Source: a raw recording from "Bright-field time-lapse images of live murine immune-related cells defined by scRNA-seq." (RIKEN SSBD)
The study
The depositors filmed single live mouse cells in bright field, isolated them with an automated cell picker and profiled them by single-cell RNA sequencing, which gave each cell its type. One set covers three cell lines (T cell, leukemia, hematopoietic progenitor); the other covers primary peripheral blood mononuclear cells (CD4+ T, CD8+ T and B cells).

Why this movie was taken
It is one of many recordings in the primary blood set, which pairs a cell's label-free appearance with its sequencing-defined type. This cell was typed as CD8+ T; any other cell in view is of unknown type. No treatment, stimulus or control is recorded; medium, temperature and substrate are unknown. Nikon Ti2-E inverted microscope, 20x objective, one focal plane, 30 frames, 1 min apart, 0 to 29 min. Grey level is optical contrast and depends on focus; there is no reporter. The field is a 32 x 32 µm crop, enlarged 4x (bicubic) to 0.08 µm per pixel from 0.32, so fine detail is limited. The crop appears to be re-centred on the cell in each frame (inferred), so travel cannot be read. Contrast is fixed; no frames were dropped or averaged.

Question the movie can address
How do the cell's outline, size and internal texture look over 29 min, and do they change?

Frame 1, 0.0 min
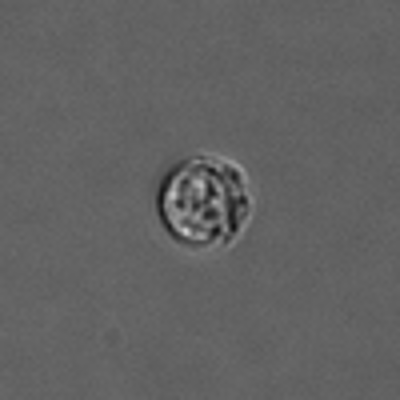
A single mouse CD8+ T cell, typed afterwards by its RNA, sits alone in the field. Circulating CD8+ T cells are small lymphocytes, mostly quiescent: a nucleus packed with condensed chromatin fills most of the cell, and the thin cytoplasm holds a few mitochondria, the Golgi and the centrosome. A cortex of actin and myosin under the membrane keeps such a cell round. Chemokine, adhesion or antigen signals can remodel that cortex, so the cell polarizes into a leading edge and a trailing uropod, or spreads. No stimulus is recorded here, so the movie asks whether shape, size and internal texture hold steady or shift spontaneously over 29 min.

At the start the cell is compact and nearly round, about 7.5 µm across, with no extended protrusion or bleb, as expected of an unspread lymphocyte. It is already asymmetric inside: a large, mottled rounded body, probably the nucleus with clumped chromatin, lies against one side, leaving a crescent of probable cytoplasm on the other. Dark spots in that crescent could be mitochondria or other organelles, which often gather beside the nucleus in T cells, but bright field cannot identify them. The sharp, continuous margin suggests an intact cell, though one frame cannot establish viability or activation.

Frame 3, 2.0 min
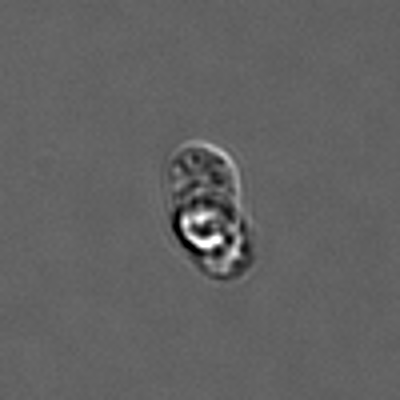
The T cell breaks its round symmetry and polarizes. It is still round at 1 min, then within the next minute becomes a two-lobed body roughly 11–12 µm long and 6 µm wide, with a shallow indentation on one flank. A change this fast probably comes from rearranging existing cortex rather than growth: actomyosin contracts in one region while the cortex yields or actin polymerizes at another. That is how lymphocytes start amoeboid movement in other settings. Both lobes are narrower than the original cell, which favours one reshaped cell over two overlapping ones, but does not prove it.

The cell stays centred in view, yet the faint background slides past it at 7–8 µm/min, so it is moving, toward its smaller end. That argues against this end being a trailing uropod. The cell moved the same way while still round, however, so some of the travel is probably passive drift and front and rear remain guesses. The strongly contrasted body between the lobes may be a thick or out-of-focus region containing the nucleus. The boundary I called nuclear had already blurred into mottling at 1 min, so that assignment is now less secure; rotation or a focus shift could explain it.

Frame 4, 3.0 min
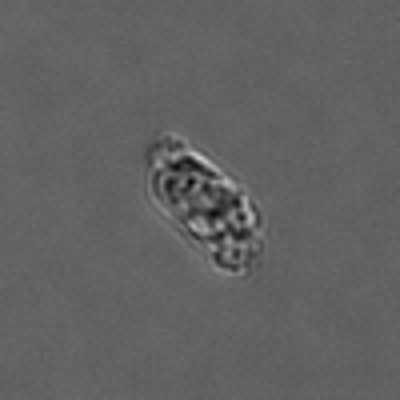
The T cell keeps its polarized shape but redistributes its contents into a single elongated body, now roughly 13 µm long and still about 6 µm wide. The flank indentation has largely smoothed out into nearly straight sides, and the continuous outline strengthens the one-cell reading. Its projected area is now about a third larger than when round, so the cell has probably flattened as well as stretched. Cortical tension along the flanks, with yielding or actin-driven extension at the ends, would produce this form. Both ends now carry small, uneven protrusions, possibly ruffles or blebs at one and a uropod at the other. The background shows the cell moving about 10 µm/min toward the larger ragged end, which makes that end the likelier front, unless the cell is simply being carried.

The strongly contrasted body has given way to mottling through most of the cell within one minute. A nucleus would not disappear, so that contrast was more likely a thick, rounded bulge that has since flattened, perhaps as the cell settled closer to the substrate; a focus change could contribute. The nucleus probably lies in the broad middle, but its boundary cannot be traced.

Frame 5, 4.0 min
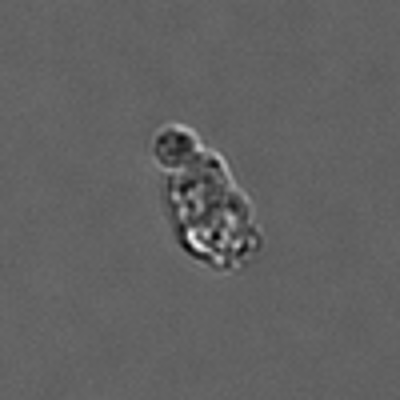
The T cell concentrates its shape change at one end, where the small uneven protrusion seen a minute ago has become a round knob about 3.5 µm across, joined to the body by a narrower neck. Overall length stays near 13 µm, so the cell has mainly redistributed its contents rather than stretched further. The background shows the cell moving at about 9 µm/min away from the knob, so the knob trails. That favours a uropod, the rear knob that myosin-driven contraction sets behind a neck in migrating T cells, where the front is a lamellipodium [PMC2808253]; another CD8+ T cell in this set carries just such a trailing knob for much of its recording. A bleb is the main alternative, with contraction pushing cytoplasm into a region where the cortex was weak or loose. Dark spots inside the knob might be organelles, which would fit a uropod better than a fresh, usually clear bleb, but they could be optical. Passive drift could also carry the knob behind.

The body's flank is now scalloped, and the opposite, leading end carries small irregular projections, so the cortex is active in several places. Blebbing under stress or early apoptosis remains possible; whether the knob persists, retracts or multiplies will help decide.

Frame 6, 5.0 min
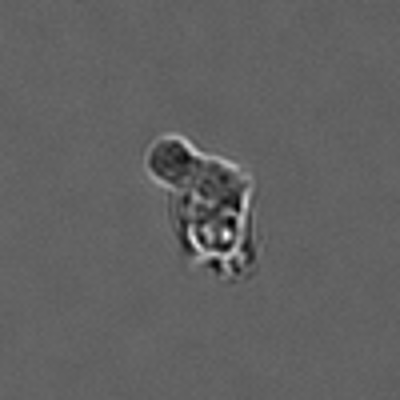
The T cell enlarges its knob and bends between knob and body. The knob is now about 4 µm across, its neck has widened from roughly 2 to 3 µm, and its edge runs more smoothly into the body, while overall length stays near 13 µm. Cytoplasm has probably flowed in from the body under cortical pressure. The knob's dark spots have largely given way to a more even interior, so they are weak evidence for organelles.

The opposite end is now a smooth, strongly contrasted curve with small, irregular projections beyond it. These could be membrane tags or retraction fibres, but the cell is moving toward this end at about 7 µm/min, so small leading-edge ruffles are at least as likely. The knob still trails, which keeps a uropod as the preferred reading, although drift of the whole cell would look the same. The knob's persistence without a burst of new blebs makes apoptosis less likely, but does not exclude it.

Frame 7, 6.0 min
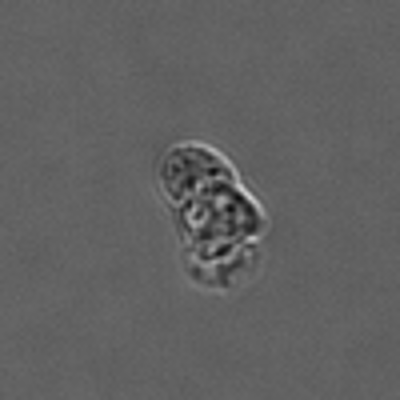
The T cell fills its trailing knob into a broad lobe and extends a thin flap at the opposite end. The lobe has widened from about 4 to 5.5 µm and its neck from 3 to about 5 µm, while overall length is only slightly shorter, near 12.5 µm. Cytoplasm has therefore probably kept flowing in, and the coarse spots now inside the lobe suggest organelles or part of the nucleus came with it, though focus could add to that texture. Shallow notches still mark the junction, perhaps a remaining band of actomyosin tension.

The ragged projections at the other end have given way to a faint, rounded sheet about 6 µm wide, reaching 2–3 µm beyond the thicker body. Its low contrast fits a thin lamellipodium pushed out by branched actin, or a flattened bleb. It lies on the side toward which the cell is moving, as a lamellipodium at the front would, opposite a trailing lobe. The cell has slowed to about 4 µm/min, though, so the flap is not visibly speeding it up. Losing the tight neck also means that the rear knob, if it was a uropod, was not a fixed one.

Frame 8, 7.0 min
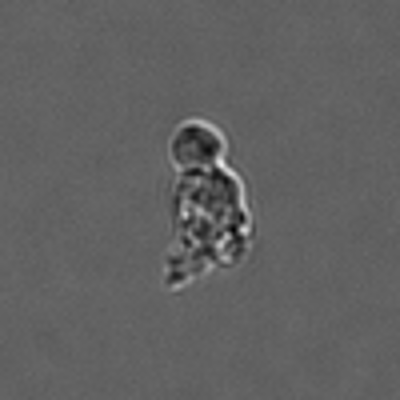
The T cell makes a round knob again at its trailing end while the thin flap at the leading end collapses. The knob is about 4 µm across behind a neck near 3 µm, and the cell has lengthened from about 12.5 to nearly 14 µm. The coarse spots that filled the lobe are now confined to the body, leaving the knob comparatively even inside. Actomyosin probably tightened around the lobe and squeezed its contents forward, re-forming a uropod. A fresh, organelle-poor bleb pushed from the lobe's tip would look similar, and one-minute sampling cannot separate these.

The broad sheet has narrowed to a ragged, pointed process at one corner, with a rounded bulge beside it. Losing it within a minute argues against a stable lamellipodium. The cell nevertheless moves at about 8–9 µm/min, directly away from the knob. A knob at what is probably the same, trailing end twice in three minutes favours a recurring rear over bleb-driven protrusion at the front. Drift could still contribute, and blebbing from stress is not excluded.

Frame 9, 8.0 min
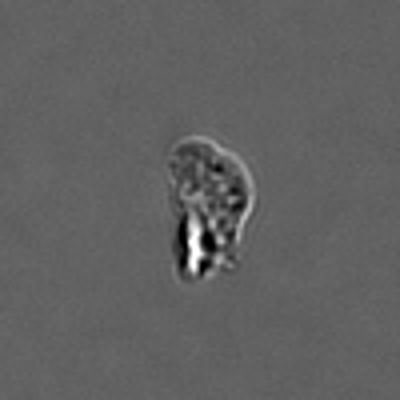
The T cell absorbs its second knob into a broad lobe and gathers the other end into a narrow, thick ridge. The neck has gone: the former knob and much of the body now form one rounded lobe about 7 µm wide, marked only by a shallow notch, while the cell shortens from nearly 14 to about 11.5–12 µm. Tension at the neck probably relaxed, so that knob and body contents merged. Knob-to-lobe conversion has now happened twice, so this rear structure forms and dissolves rather than lasting as a fixed uropod.

The ragged process at the other end has given way to a compact ridge about 3 µm wide, with small tags beside it. Its very strong contrast suggests a thick, raised cylinder or upturned fold focusing light like a lens, though a focus shift could exaggerate it. Contraction probably pulled the ragged process in. The cell is still moving toward this ridge at about 9 µm/min, so it is unlikely to be a trailing uropod, and the broad lobe opposite is not a leading front unless the cell is being carried backward by drift.

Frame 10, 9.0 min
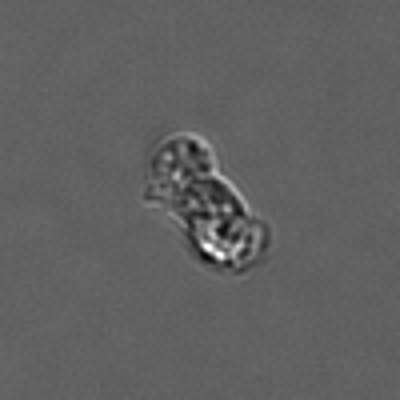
The T cell stretches out again and constricts slightly between its lobe and body, while the compact ridge at the other end loosens. It lengthens from about 11.5–12 to nearly 13 µm, and the broad lobe becomes a rounded head about 5 µm wide, set off by a sharp notch on one side. Unlike the even knob at 7 min, this head is mottled throughout, so organelles probably moved into it. That suggests cortical tension is pinching an already filled lobe rather than a fresh, clear bleb emerging. A small, angular flap beside the head, reaching about 2 µm out, could be a local actin-driven protrusion or an attached membrane fold.

The ridge has given way to a broader end about 6 µm wide with fold-like texture and a faint rim. The cortex there probably relaxed and spread, though refocusing could contribute. The cell moves about 12 µm/min toward this broad end, with the pinched head trailing, which fits a spreading front and a contracting rear. Part of that speed may be drift.

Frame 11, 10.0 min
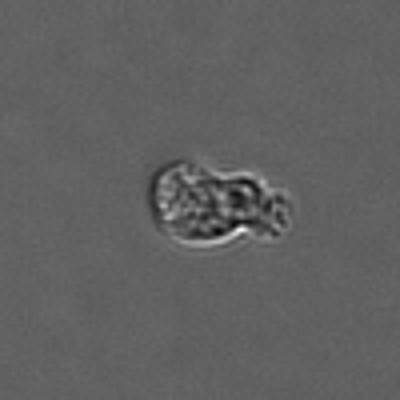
The T cell shortens and takes on a tapered, hand-mirror form, with one broad lobe and a narrow, ragged tail. Length falls from nearly 13 to about 11 µm, while the broad end widens to nearly 7 µm and the other narrows to a lumpy process about 3–4 µm wide behind a waist. Actomyosin contraction at the narrow end probably squeezed cytoplasm toward the broad one, where a looser cortex or actin growth gave it room. In other settings, migrating T cells look like this, with a broad front and a trailing uropod.

The long axis has also swung by roughly 40°, as if the cell pivoted or re-extended in a new direction, so matching its ends to those of the last frame is probable rather than certain. If the match holds, the end that was leading is now the narrow one. The cell keeps moving at about 8 µm/min in nearly its old direction, oblique to its new axis, so shape and travel no longer agree. The hand-mirror form therefore does not identify a front here, and some of the movement is probably passive. The small flap beside the head is no longer distinct, so it was short-lived.

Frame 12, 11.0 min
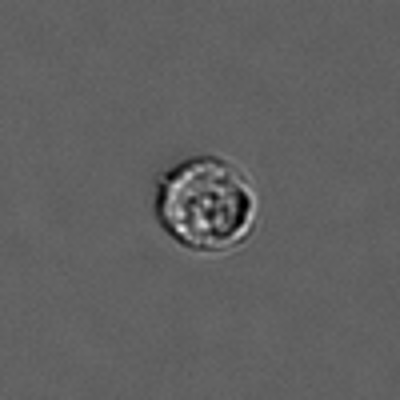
The T cell abandons its polarized shape and rounds up within one minute. The narrow tail and waist are gone, and the 11 µm body is now a nearly circular cell about 8 µm across, close to its starting size. The tail probably let go of any attachment and was pulled in as cortical tension evened out around the cell, so the contents flowed back into the most compact shape. Alternatively, the cell may have tipped up so that we see it end-on: the broad lobe was already nearly 7 µm wide, and one focal plane cannot exclude this.

A coarsely mottled interior with a strongly contrasted crescent on one side recalls the asymmetry at 0 min, perhaps the nucleus lying off-centre, though focus could contribute. The smooth, intact margin without multiple blebs or marked shrinkage weakens the apoptosis reading. If this is true rounding, polarity here is reversible, and the tail at 10 min was not a stable uropod.

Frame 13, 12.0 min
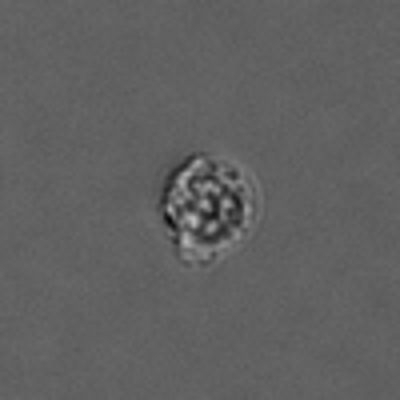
The T cell holds its round shape for less than a couple of minutes before it starts to break symmetry again. From about 8 µm across it has become slightly elongated, about 9 by 7.5 µm, with a blunt lobe roughly 3 µm wide reaching about 2 µm beyond the body beside a sharp notch, and a small angular corner opposite. The lobe is pale and nearly free of coarse spots, so it is probably fresh cytoplasm pushed out by cortical pressure or branched actin. Whether it is a bleb or a lamellipodium cannot be told.

The margin has lost much of its strong contrast, which fits edges thinning as the cell settles or spreads, though a focus shift would do the same. Inside, coarse clumps now fill a rounded region about 5 µm across, with paler material around it. This is probably the nucleus with condensed chromatin, with a cytoplasmic rim. The renewed protrusion suggests that rounding was a pause between bouts of polarization rather than a return to rest.

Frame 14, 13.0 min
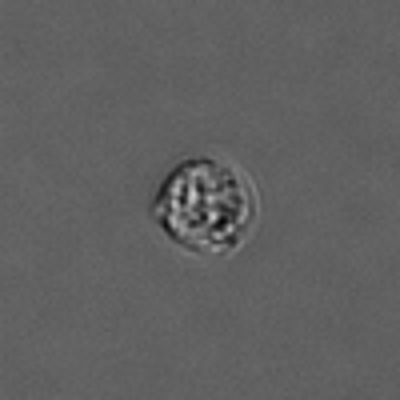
The T cell takes its new lobe back and returns to a nearly round shape about 8 µm across, so the symmetry breaking at 12 min did not develop into polarity. The notch has gone and a smooth, continuous margin closes over the lobe's place. Cortical tension probably drew the protrusion back in, as happens in other cells when actin and myosin reassemble under a bleb. A retracting lamellipodium would look the same at this sampling. A small pointed corner, about 1 µm long, now stands out near the former notch, perhaps a membrane fold or an attachment point under tension.

Inside, the rounded group of clumps has given way to mottling across most of the cell, with the strongest contrast off-centre. Rotation or a small focus change could do this, so I hold the nuclear assignment at 12 min less firmly. My reading of rounding as a brief pause was also premature: the cell has stayed compact since 11 min, with only a short-lived protrusion.

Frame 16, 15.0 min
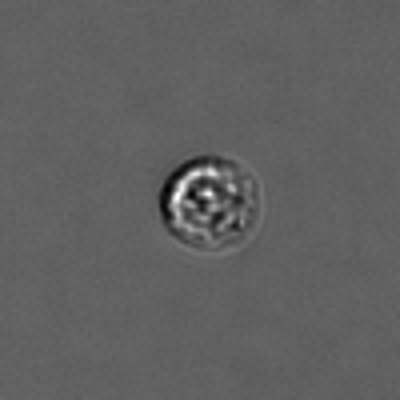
The T cell completes its rounding and stays round. The pointed corner is gone by 14 min, and by 15 min a smooth, nearly circular margin encloses a cell still about 8 µm across. The corner was therefore a short-lived membrane fold or attachment that let go or was drawn in, and cortical tension is probably now nearly even around the cell. With no new lobe for two minutes, this looks more like a real lull in protrusion.

Inside, the texture changes every minute although the outline barely moves. Scattered dark spots at 14 min give way to a clumped, rounded region roughly 5–6 µm across, set toward one side, with a paler rim opposite. This resembles the layout at 0 min and modestly revives the reading of an off-centre nucleus beside cytoplasm. Organelle movement or slow rolling could rearrange the spots, but the stronger edge contrast on the nuclear side also fits a focus shift or a taller, rounder cell.

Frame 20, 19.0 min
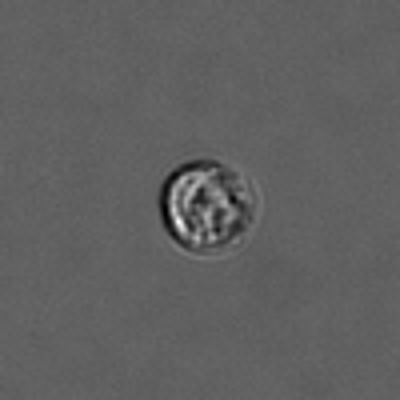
The T cell stays rounded, about 8 µm across, through these four minutes, so the lull in polarization now spans roughly eight minutes. It does not stay put, however: the background slides past at 11–14 µm/min, in much the same general direction as before. A cell with no front that travels more than its own diameter each minute is probably being carried, by slow flow or by rolling along the bottom. Its earlier movement while polarized may therefore also have been partly passive.

Its cortex is not fully quiet. At 16 min a spike about 1 µm long stands out on one side and is gone a minute later; it could be a microvillus, an attachment fibre or merely a passing particle. At 18 min the opposite margin flattens, with a shallow dent beside a pale patch about 3 µm wide, and by 19 min it has largely rounded out again. Probably the cortex there weakened briefly and cytoplasm pressed in, then tension evened out before polarity could build. Coarse clumps keep rearranging inside, as organelle movement, rolling or refocusing would all produce. The strong edge contrast has stayed mostly on the same side despite this reshuffling, so it may be partly optical, and I trust it less as a marker of nuclear position. Without repeated blebs or shrinkage, nothing here points to apoptosis.

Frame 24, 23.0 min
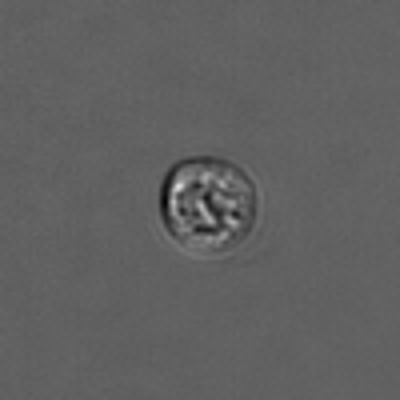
The T cell stays rounded, about 8 µm across, so apart from the brief lobe at 12 min it has now gone some twelve minutes without polarizing. It is still carried along at 11–12 µm/min. Its cortex yields locally. The margin has a small notch at 20 min, is slightly angular at 21 min and flattens along one flank at 22 min, then rounds out by 23 min. Each dent appears in a different place and lasts about a minute, which suggests small local imbalances between cortical tension and internal pressure, with no region dominating long enough to become a front or rear.

From 22 min a pale rim about 1 µm wide, poor in coarse spots, borders one side, and the margin loses contrast. The empty background loses contrast at the same time, so the softer margin is at least partly an imaging effect, not evidence that the cell is flattening. The rim could be thinly spread cytoplasm, but the diameter has not grown. The dark clumps rearrange again without a traceable nuclear boundary. The intact, unshrunken outline still gives no sign of apoptosis.

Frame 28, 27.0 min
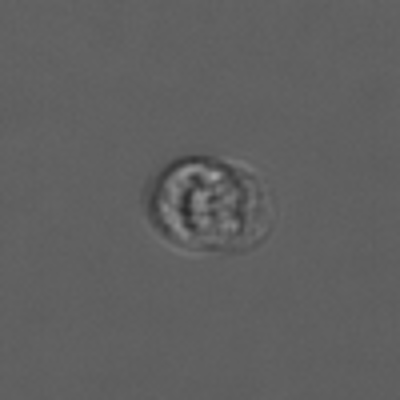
The T cell probably stays round and keeps being carried along at about 12–13 µm/min; the thin sheet that seems to grow from it is more likely a second image of the moving cell than a protrusion. A faint crescent appears at 24 min, widens at 25 min and by 26 min reaches about 3 µm beyond the body, making the outline roughly 11 µm long. By 27 min it has shifted around the margin and reaches about 2.5 µm. Its smooth arc resembles the cell's own curvature and lies broadly on the side toward which the cell is moving. Meanwhile the body and the empty background both lose contrast together, as happens if two neighbouring camera fields are blended and the cell has moved a few micrometres between them. Another CD8+ T cell in this set shows the same faint crescent with the same fading.

A lamellipodium driven by branched actin, a flattened bleb or a second cell would also give a pale curved edge, and none is excluded. The shift around the margin then need not mean that actin assembly moved along the edge. The softer outline and texture at 27 min cannot be read as spreading. The round, unshrunken body remains the only firm observation.

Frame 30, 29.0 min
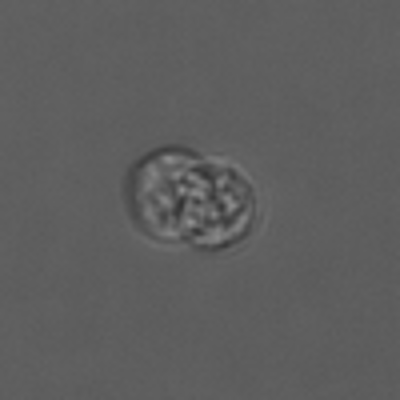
The T cell ends the movie as two overlapping outlines, which most likely record one moving, rounded cell twice rather than a new two-lobed shape. By 28 min the pale crescent is no longer distinct on the leading side, and a faint cap borders the trailing side instead. By 29 min two discs lie about 3–4 µm apart, each nearly as wide as the earlier round cell. A faint copy that first lies ahead and later behind is what a blend of two camera fields would give as the later exposure becomes the stronger one. At about 11–13 µm/min the offset corresponds to roughly 15–20 s of travel. Contrast in cell and background has fallen to about half its earlier level, as blending would produce.

A cell that had pushed cytoplasm into a full lobe, or a second cell lying above or below, could look similar, so the final shape is uncertain. Nothing here shows division. Over 29 min this intact CD8+ T cell has gone from round to polarized and back to round, with its trailing knob forming and dissolving, and without clear sustained growth. It has also moved nearly 290 µm on an almost straight course whether round or polarized, so much of that travel was probably passive. What triggered the polarized bout remains unknown.

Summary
This CD8+ T cell switches from round to polarized and back. A contractile actomyosin cortex probably sets its shape: even tension keeps it round, while local contraction or actin growth lets cytoplasm move into a protrusion.

The cell starts round, about 7.5 µm across, and becomes two-lobed by 2 min. From 3 to 10 min it is an elongated body 11–14 µm long. Knobs form at probably the same end at 4 and 7 min, and each broadens into a lobe within one to two minutes. The other end changes from ragged projections to a thin flap, a compact ridge and a broad rimmed end, then probably a narrow tail at 10 min.

By 11 min it has rounded to about 8 µm. It stays compact for some twelve minutes, with a brief lobe at 12 min and short-lived dents. From 24 min a pale crescent, and at 29 min a second disc, overlap the cell. They are probably a second image of the same moving cell, so its late shape is uncertain.

Although the view is centred on the cell, the background slides past it at 4–14 µm/min, for a nearly straight course of about 290 µm. From 4 to 9 min the knob or lobe trails, which favours a transient uropod. The cell moves as fast when round, however, so much of the travel is probably drift or rolling. No trigger can be read.

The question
The movie answers this partly. It answers clearly for outline up to 23 min, which changes reversibly: round at 0, elongated and knobbed at 5, tapered at 10 and round at 15 min. The two-lobed outline at 29 min is probably an imaging effect. For size, the round diameter changes little, from about 7.5 to 8 µm, within measurement error. Projected area is about a third larger while the cell is elongated and falls back on rounding, which fits flattening; volume cannot be measured. For texture, the coarse mottling rearranges almost every minute, and the early knobs look more even than the body. One focal plane cannot separate moving organelles, a rolling cell and refocusing, and the contrast lost after about 21 min is shared by the empty background. One cell cannot show whether this behaviour is typical of CD8+ T cells.

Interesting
1. The cell is polarized for about nine minutes, then round for at least twelve, while moving in much the same direction throughout. Adhesion may come and go while slow flow carries the cell, or cortical tension may change intrinsically. Tracking neighbouring cells and inert beads, on adhesive and non-adhesive substrates, would separate drift from crawling.

2. The knob trails at 4, 5 and 7 min, opposite ragged projections or a thin flap. Migrating T cells carry a lamellipodium in front and a uropod behind [PMC2808253], so a short-lived uropod is likelier than a leading bleb; my confidence is moderate. Blebs grow within tens of seconds [PMC9337749], too fast for one-minute frames. Imaging actin, myosin and membrane reporters every few seconds would decide.

3. The late crescent and double disc look like a protrusion, or like two cells, but cell and background fade together and another moving CD8+ T cell in this set shows the same doubling. Blending of neighbouring camera fields is the likeliest cause, and a second cell is not excluded. This matters for any shape measurement tied to single-cell sequencing. The unblended fields, and doublet checks on the RNA, would decide.

